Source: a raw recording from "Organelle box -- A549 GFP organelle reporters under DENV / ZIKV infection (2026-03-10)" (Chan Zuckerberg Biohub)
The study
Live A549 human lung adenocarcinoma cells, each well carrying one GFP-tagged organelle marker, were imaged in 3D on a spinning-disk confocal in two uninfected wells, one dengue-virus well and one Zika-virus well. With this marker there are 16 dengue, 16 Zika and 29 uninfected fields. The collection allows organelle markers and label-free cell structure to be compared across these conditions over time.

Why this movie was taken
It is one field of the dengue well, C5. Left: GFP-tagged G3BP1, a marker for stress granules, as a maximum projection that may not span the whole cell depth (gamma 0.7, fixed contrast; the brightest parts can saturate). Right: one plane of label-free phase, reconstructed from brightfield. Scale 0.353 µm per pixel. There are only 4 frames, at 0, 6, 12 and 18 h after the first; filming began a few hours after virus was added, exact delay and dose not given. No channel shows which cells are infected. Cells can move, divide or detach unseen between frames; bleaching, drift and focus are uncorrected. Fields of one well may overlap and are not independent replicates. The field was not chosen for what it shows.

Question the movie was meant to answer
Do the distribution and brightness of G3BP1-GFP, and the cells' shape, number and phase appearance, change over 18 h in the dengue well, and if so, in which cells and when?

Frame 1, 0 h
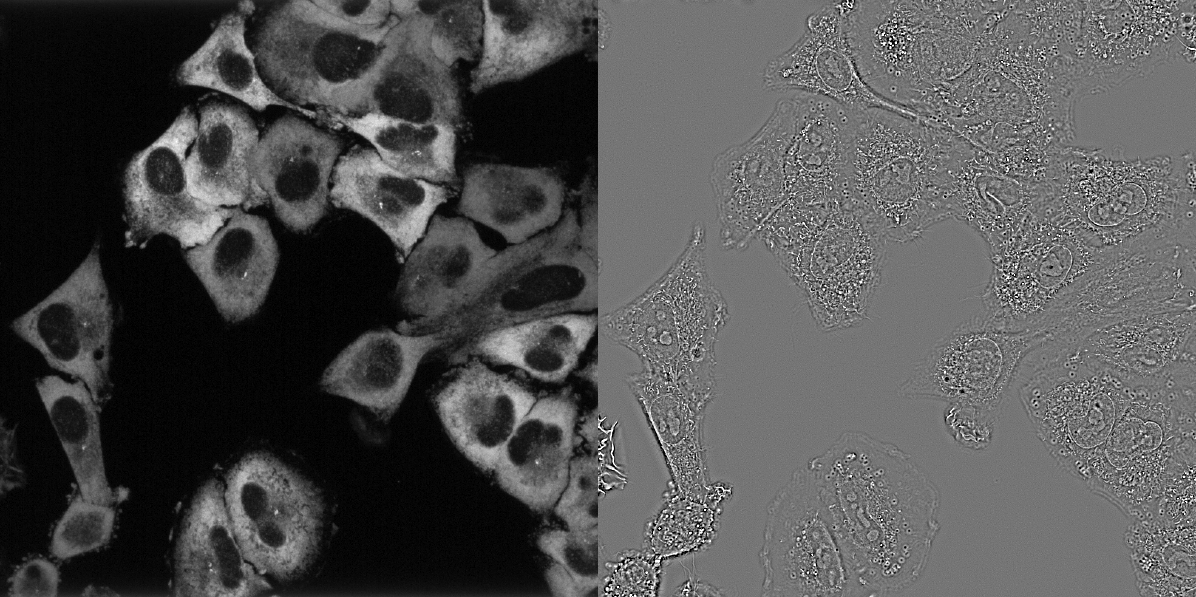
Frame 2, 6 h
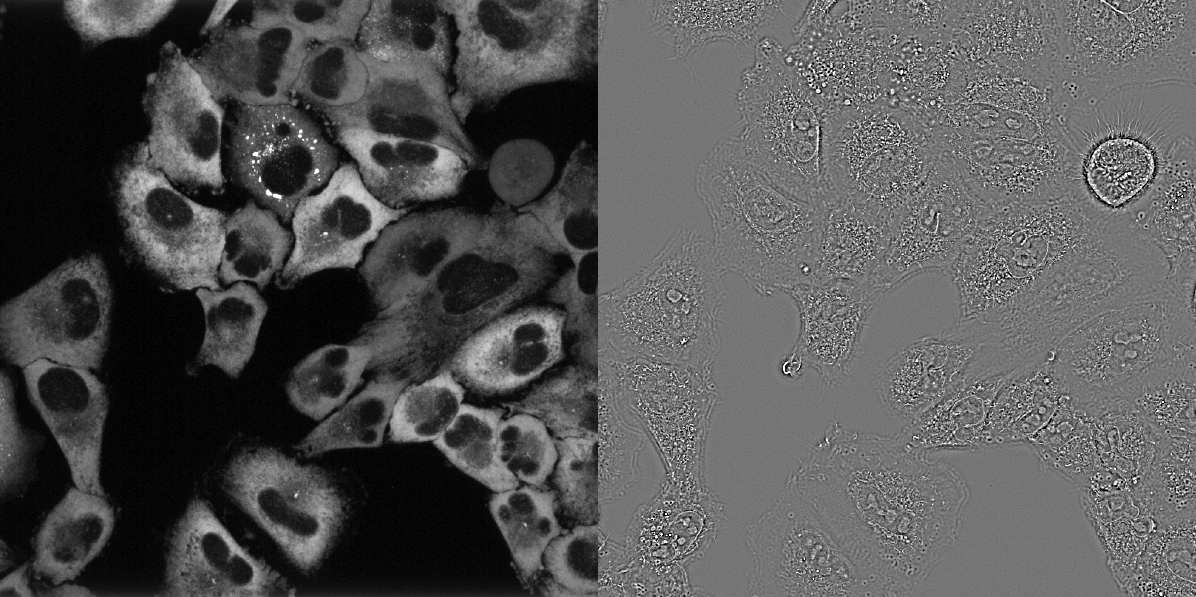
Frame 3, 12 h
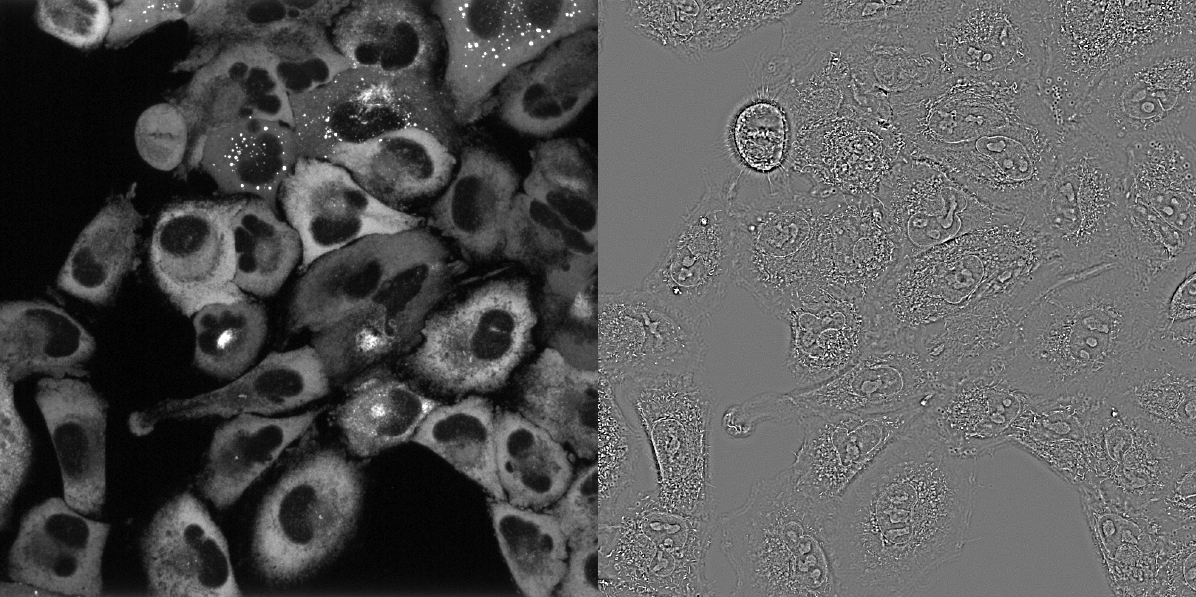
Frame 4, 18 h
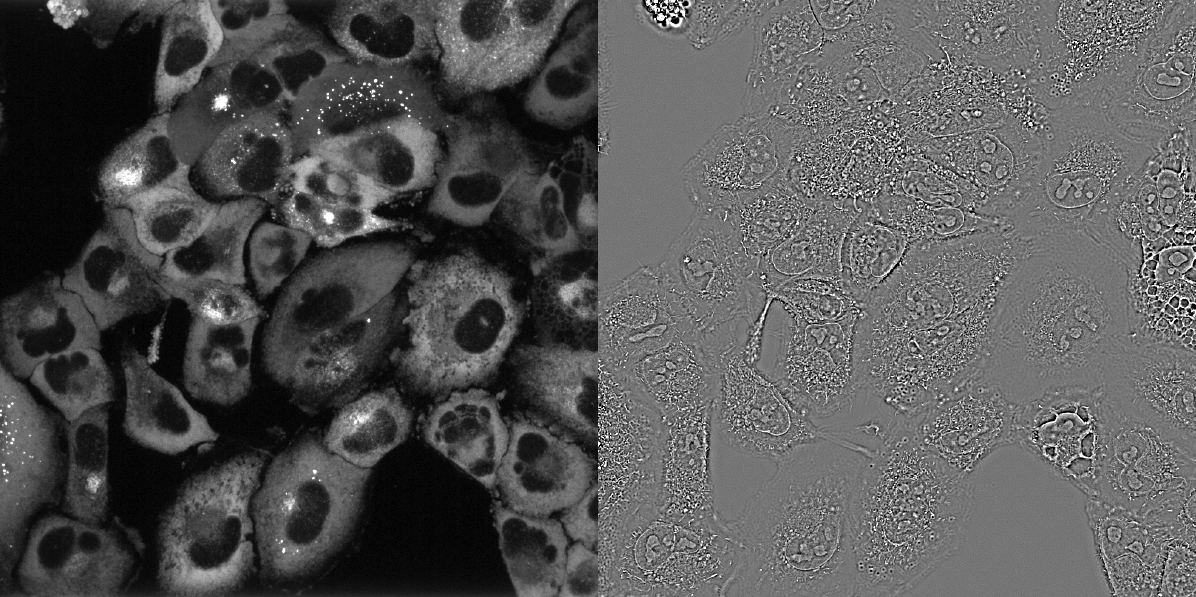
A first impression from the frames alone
One cell may show a sequence: nuclear notch, then G3BP1-poor nuclear hollow, then granules, patch and holes. A G3BP1-rich cell in this position has a two-lobed nucleus and a few specks at 6 h. At 12 h its cytoplasm is still bright, but a rounded, dimmer zone with faint specks sits between the nuclear lobes. At 18 h the cell in nearly the same place has a compact bright patch, many small granules, several rounded G3BP1-free holes, one rounded intermediate-intensity body and a frayed edge. If it is one cell, a juxtanuclear compartment appears before G3BP1 condenses and before the cytoplasm or nucleus breaks up. Membrane remodelling by dengue, followed by stress and injury, is one explanation; apoptosis or entosis could also give these parts. The holes are not sharply outlined in phase like those in the vacuole-filled cells, so they may be nuclear lobes or fragments. Position and brightness support the link, but 6 h gaps do not secure it.

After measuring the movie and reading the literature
Apparent cell breakdown is probably two neighbouring cells
What looked like one dengue-exposed cell hollowing out, making stress granules and breaking up is more likely one cell with a notched nucleus, followed six hours later by two adjoining cells whose visible nuclei look intact, only one of which has stress granules and a bright patch.

What decides this finding cannot be fully tested: no membrane marker, stack, infection marker or intermediate frame exists, and my test for a dark seam was inconclusive because its control pairs failed too. The following is therefore the likelier reading of one case.

A G3BP1-rich, star-shaped cell is present at 6 and 12 h and probably at 0 h. At 12 h a rounded zone at 0.59 of cytoplasmic brightness lies between the lobes of its nucleus. The indentation is not a new event: a phase-bright nuclear fold with a dim area beside it is already there at 0 and 6 h. Notched nuclei with dim zones exist without virus, verified by eye in two cells of one uninfected field. Whether infection makes them larger or commoner is open. My detector leaned that way (52 of 302 dengue, 27 of 112 Zika, 16 of 153 uninfected nucleus-frames), but 9 of its 12 strictest hits were gaps or edges, so those rates should not be used.

At 18 h label-free phase shows two smooth nuclear outlines, each with nucleoli. Three of four main G3BP1 holes lie in them, so these are nuclei or nuclear lobes; the fourth is unresolved. Granules and patch belong to the lower half: 13.0 against 2.9 spots per 1000 pixels. The best split through the object is 4.3-fold, compared with 1.3 to 2.6-fold in 13 other granular-cell views. The right-hand arms are separated by background, but most of the join shows no seam. I infer two adjoining cells, about 70%, perhaps daughters of the 12 h cell. One binucleate cell with one-sided granules remains possible. The maximum projection may have stacked overlapping cells, and so produced the look of one cell breaking up.

The proposed order also lacks support in two neighbours: one had granules at 6 h after a rounded nucleus without a zone at 0 h; another had a zone at 12 h and no granules at 18 h.

Ordinary and repeated: granules and bright patches in 3 of 3 other infected fields and 0 of 2 uninfected fields by eye. The nearest paper I opened reports one-sided viral clusters and G3BP1 granules in West Nile-infected A549 cells; a review says dengue induces delayed granules. Only a possible difference between sister cells would be new, and sisterhood is unproven.

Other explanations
1. One binucleate or multilobed cell with granules on one side, about 22%. For: no seam over most of the join, one overall outline. Against: granule split larger than in any of 13 comparison views.
2. A neighbour moved in (part of the 70%), about 25% overall. For: 6 h gaps, mobile cells. Against: both halves are about as G3BP1-rich as the 12 h cell; flanking neighbours are still there.
3. Ordered sequence in one cell (dengue compartment, then G3BP1 condensation, then breakdown), about 8%, overlapping rival 1. For: known juxtanuclear flavivirus compartments; my crude detector flagged more dim zones in infected than uninfected wells (52/302 dengue, 27/112 Zika, 16/153 uninfected), although it is unreliable. Against: fold present at 0 h; no break-up of the 2 nuclei outlined; 1 cell (about 300,155) with a rounded nucleus and no such zone at 0 h had granules at 6 h; 1 neighbour with a similar zone at 12 h had no granules at 18 h. Two cells narrow the claim; they do not disprove it here.
4. Apoptosis about 3%: nuclei smooth with nucleoli; debris-like edges are the only support. 
5. Entosis for the rounded body about 3%: it lies in the fold of the upper nucleus; no enclosed nucleus seen. 
6. Projection: maximum projection could stack cytoplasm, patch and nuclei of overlapping cells and hide a slanted seam; it may contribute to any reading. The single phase plane can also miss part of a nucleus.

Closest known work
Nearest opened: PMC13288479 (passages): WNV and ZIKV replication vesicles cluster on one side of the nucleus in A549, with G3BP1 granules in about 30% of WNV-infected cells at 24 h. Same cell line, juxtanuclear clustering and G3BP1 granules; differs in virus (not dengue), fixed cells, no order in one cell. 
PMC11962251 (passages): review, says DENV induces delayed granule formation, citing Xia et al. 2015 on G3BP1 granules in dengue-infected human lung epithelial cells (title only; not found in a check, not opened). 
PMC10754076 (passages): perinuclear main replication compartments of ZIKV (live) and DENV; no G3BP1 in passages read. 
PMC9640912 (passages): live DENV reporter, rising perinuclear ER signal; U2OS, no G3BP1 in passages read. 
PMC5225315 (passages): no granules in DENV Huh7 in that assay, few oscillating ones earlier; differs from the granules here. 
PMC6613768 (passages): ZIKV relocates stress-granule proteins; not dengue. 
Left as new: only a possible difference between sister cells, unproven; one search found nothing relevant.

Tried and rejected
Nuclear-notch detector: finds the 12 h target but is unreliable. Inspecting its 12 strictest hits, only 3 are lobed nuclei (the target, 1 dengue, 1 Zika); 9, including the only uninfected one, are cell gaps or edges. Of 3 weaker uninfected hits inspected, 2 are true notched nuclei (un2_4, 18 h) and 1 is a smooth nucleus. Its rates therefore neither support nor exclude enrichment by infection. For completeness, solidity <=0.80: dengue 52/302, Zika 39/112, uninfected 14/153; ratio <=0.65 with area >=150 px: 15/302, 11/112, 3/153. All lean towards more in infected wells, against my 'ordinary' reading.
Spot count: 4-8 to 15-17 per 10,000 px in dengue, 9.8 to 17.8 in Zika, falling in both uninfected fields; it counts cell edges too. Saturated pixels reach 534 in an uninfected field (un2_4, 6 h), so saturation is not specific; the patch count fails as well. 
GFP seam test inconclusive and its controls failed. Hand disks at 0 and 6 h are unreliable.

